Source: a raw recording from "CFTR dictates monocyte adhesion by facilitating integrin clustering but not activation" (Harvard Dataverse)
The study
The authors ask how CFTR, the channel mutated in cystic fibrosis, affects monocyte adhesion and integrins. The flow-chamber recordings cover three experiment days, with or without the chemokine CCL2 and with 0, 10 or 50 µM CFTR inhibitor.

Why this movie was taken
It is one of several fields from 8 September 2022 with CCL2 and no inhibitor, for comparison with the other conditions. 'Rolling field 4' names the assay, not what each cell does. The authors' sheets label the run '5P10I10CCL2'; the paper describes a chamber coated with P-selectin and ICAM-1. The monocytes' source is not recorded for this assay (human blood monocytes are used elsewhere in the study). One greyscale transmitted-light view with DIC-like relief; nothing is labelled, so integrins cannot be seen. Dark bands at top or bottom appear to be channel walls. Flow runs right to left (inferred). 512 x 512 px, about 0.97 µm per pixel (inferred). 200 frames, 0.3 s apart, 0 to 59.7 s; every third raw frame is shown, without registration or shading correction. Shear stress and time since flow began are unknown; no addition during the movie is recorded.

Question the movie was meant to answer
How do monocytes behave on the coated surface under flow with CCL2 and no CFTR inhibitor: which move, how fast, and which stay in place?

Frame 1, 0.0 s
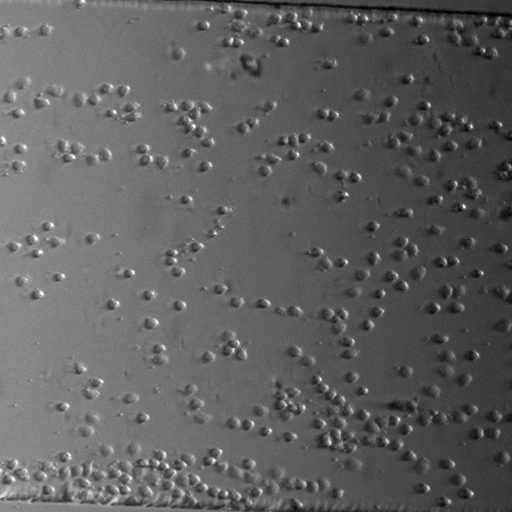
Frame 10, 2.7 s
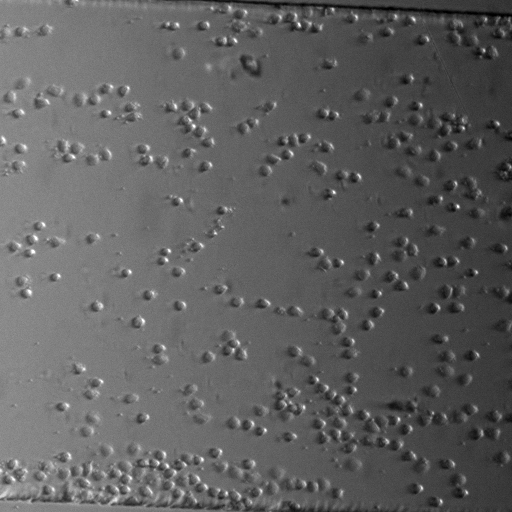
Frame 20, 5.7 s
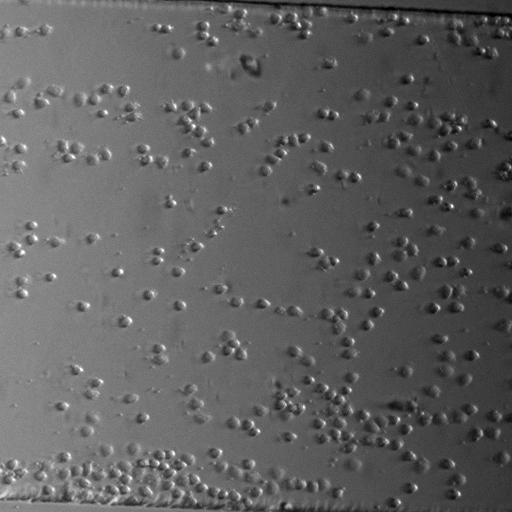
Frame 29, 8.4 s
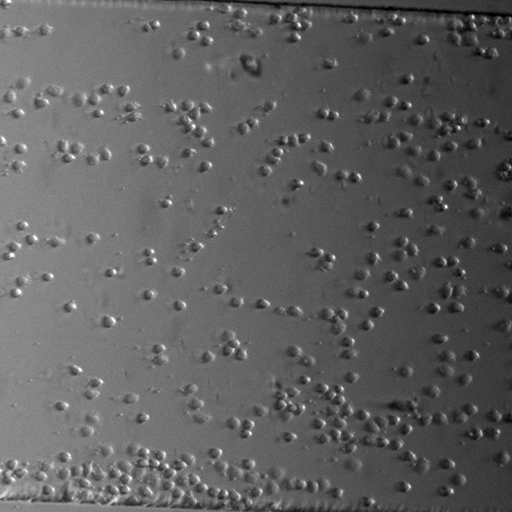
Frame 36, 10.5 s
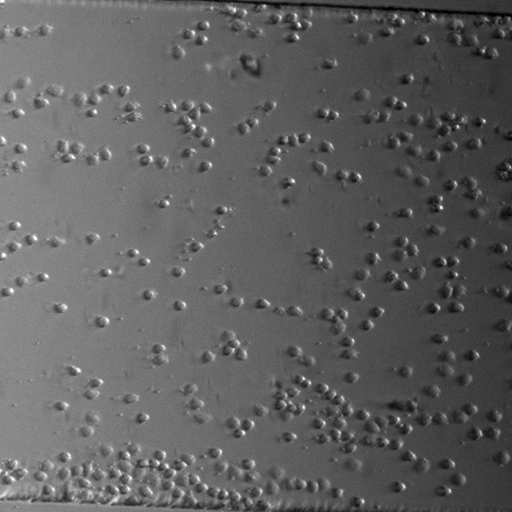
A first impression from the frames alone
Slow creep marks the held cells that will later be released. The summary measurement gives eight held cells that later let go creeping at 0.06-0.17 µm/s in the first 14 s, against a median of 0.007 µm/s for 210 cells that stayed. The contact sheets agree for one: a cell in the downstream group creeps a few micrometres over about 31 s, then jumps about 10 µm and later leaves. Inference: the held class contains at least two states, truly fixed cells and very slow rollers or weakly held cells. Creep could separate these states in every condition of the study, where a simple moving/still threshold would merge them.

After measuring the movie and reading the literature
Held monocytes creep downstream before letting go
In this one movie, 7 of the 8 measured held objects that slid faster than 0.05 µm/s in the first 15 s later left their place, against 1 of 168 slower ones, but in five other recordings of the dataset only 11 of 29 such creepers left, so creep is a warning sign and not a reliable forecast.

The decisive tests (adhesion blockade, known shear, imaging of the rear attachments) cannot be made with these files, and the one generalisation test that could be made came out weak. Over five other fields 11 of 29 creeping objects released, against 17 of 1314 others; one field, CCL2 field 1, is negative (1 of 10 against 3 of 204). What follows is a claim about this movie.

Here the first reader's observation holds. Of 176 held objects measured consistently by two trackers, 7 of 8 faster than 0.05 µm/s in the first 15 s later left their site, against 1 of 168 slower ones. One of the eight releases is a crawling fragment, leaving seven clear cells. Stayers scatter about zero, drift is at most 0.09 px, and none moves upstream faster than 0.03 µm/s; the quoted 0.007 µm/s for stayers is noise. One cell beside the wall, outside the analysed area, left with little creep (0.018-0.023 µm/s), and plain tracking gave a lower AUC of 0.87 with some unsettled cases.

The motion speeds up. Median speed is 0.075 µm/s at 30-20 s before release, 0.15 at 8-5 s and 0.27 at 3-1.5 s. All seven cells exceeded their own early speed at 5-3 s, five of them more than twofold, but only four clearly at 8-5 s; the last second is partly fixed by how release is defined. No tracked moving cell was within 33 px, though very fast ones would be missed.

Vehicle field 4 (3 of 5 against 9 of 85) and CCL2 field 3 (6 of 10 against 5 of 521) show enrichment and, in most releases, a late acceleration; but nearby moving cells make collision possible in 7 of 12 and 5 of 11 releases there. Seeing it in one vehicle field suggests CCL2 is not required; single fields cannot compare conditions, and no effect of CFTR can be judged.

Gradual failure of load-bearing attachments is the favoured cause, by analogy with tether breaks in rolling neutrophils (PMC4928115), but no adhesion molecule or tether is visible, so this is untested. The reader's two states are only partly supported: 3 of 79 initially still cells in vehicle field 4 sped up later and let go (2 more let go without this), so creep may be a stage as well as a class. A single creep threshold does not sort states across conditions as proposed.

The source paper could not be opened. Slow rolling and tether failure are known; the counted, accelerating creep of held monocytes was not found in a limited open-access search.

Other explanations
1. Stage drift or tracking noise. Main movie: excluded (drift <=0.09 px, stayers symmetric, no upstream movers). Elsewhere noise is larger: apparent upstream movement beyond 0.03 µm/s in 37 of 395 (10 µM field, 12 beyond 0.05), 3 of 214, 1 of 113 and 4 of 531, so creep there is less secure.
2. Collision by rolling cells. Main: no tracked mover within 33 px; fast untracked cells not excluded. Vehicle field 4: a mover within 6-13 px in 7 of 12 releases; CCL2 field 3: within 8-14 px in 5 of 11, so collision is open there. About 10% for main.
3. Steady very slow rolling that just crosses a moving/still threshold. Fits (233,176) in vehicle field 4 and the fragment; against: rising speed in 7 of 7 main cells. About 20%.
4. Two stable classes, fixed and weakly held (the reader's view). Fits main (7 of 8 against 1 of 168); against: late creepers in vehicle field 4, and 18 of 29 creepers elsewhere that stayed. About 30%, overlapping with the preferred account.
5. Active crawling. Against: downstream only and ending in release. About 5%.
6. Flow or focus change. Main: sharpness flat. CCL2 field 3 and the 10 µM field have mid-movie steps and were analysed after them; vehicle field 4 loses sharpness steadily and jumps at the end, so it remains open there.

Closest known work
Nearest opened: PMC4928115 (passages). Rolling mouse neutrophils on P-selectin at 10 dyn/cm2; each tether break gives a forward microjump, so tethers bear load. Same: attachments failing under flow move the cell downstream. Left as new: seconds to tens of seconds of sub-threshold creep in held monocytes before they let go, counted against cells that stayed.
PMC13685610 (opened): related study; only its reference list matched, nothing comparable seen.
Openings only, not opened: PMC8417109 and PMC9692129 (integrin states and P-selectin-induced activation under flow), PMC7013535 (catch-bond adhesion model), PMC7547726 (accelerating creep forecasts failure of materials).

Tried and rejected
- Detection-linked tracks alone: AUC 0.86-0.87 in main, 0.82-0.85 in vehicle field 4, 0.48-0.63 in CCL2 fields 1-3. Kymographs showed identity swaps with passing rollers, so site vacancy was used instead.
- Vacancy alone: AUC 0.978 main, 0.75 vehicle field 4, 0.905 CCL2 field 3, 0.63 CCL2 field 1; contaminated by rollers passing empty sites, hence the two-tracker agreement. This selection was made after seeing results, and raised the main AUC and lowered that of field 1 to 0.51.
- Relief strength as predictor: about 0.5 in main.
- Creep speed in the first and second half of the window does not correlate among stayers of main (0.06), as expected of noise, but does in vehicle field 4 (0.50) and the 10 µM field (0.42), so stayers there carry real or systematic motion.
- Known faults: (233,176) in vehicle field 4 visibly crawls away but is scored as staying; several a check speeds outside main are negative or near zero.
- Artefact check: one transmitted-light plane, no projection or averaging in the raw frames. Keeping every third frame (0.3 s) cannot create 2-6 µm of creep, but hides how abrupt the exit is and brief contacts. Pixel size and frame time are inferred, so absolute speeds scale with them; counts do not, given the fixed cut.
- A check printed nothing and was repeated. The last two searches were refused and no calls remain.

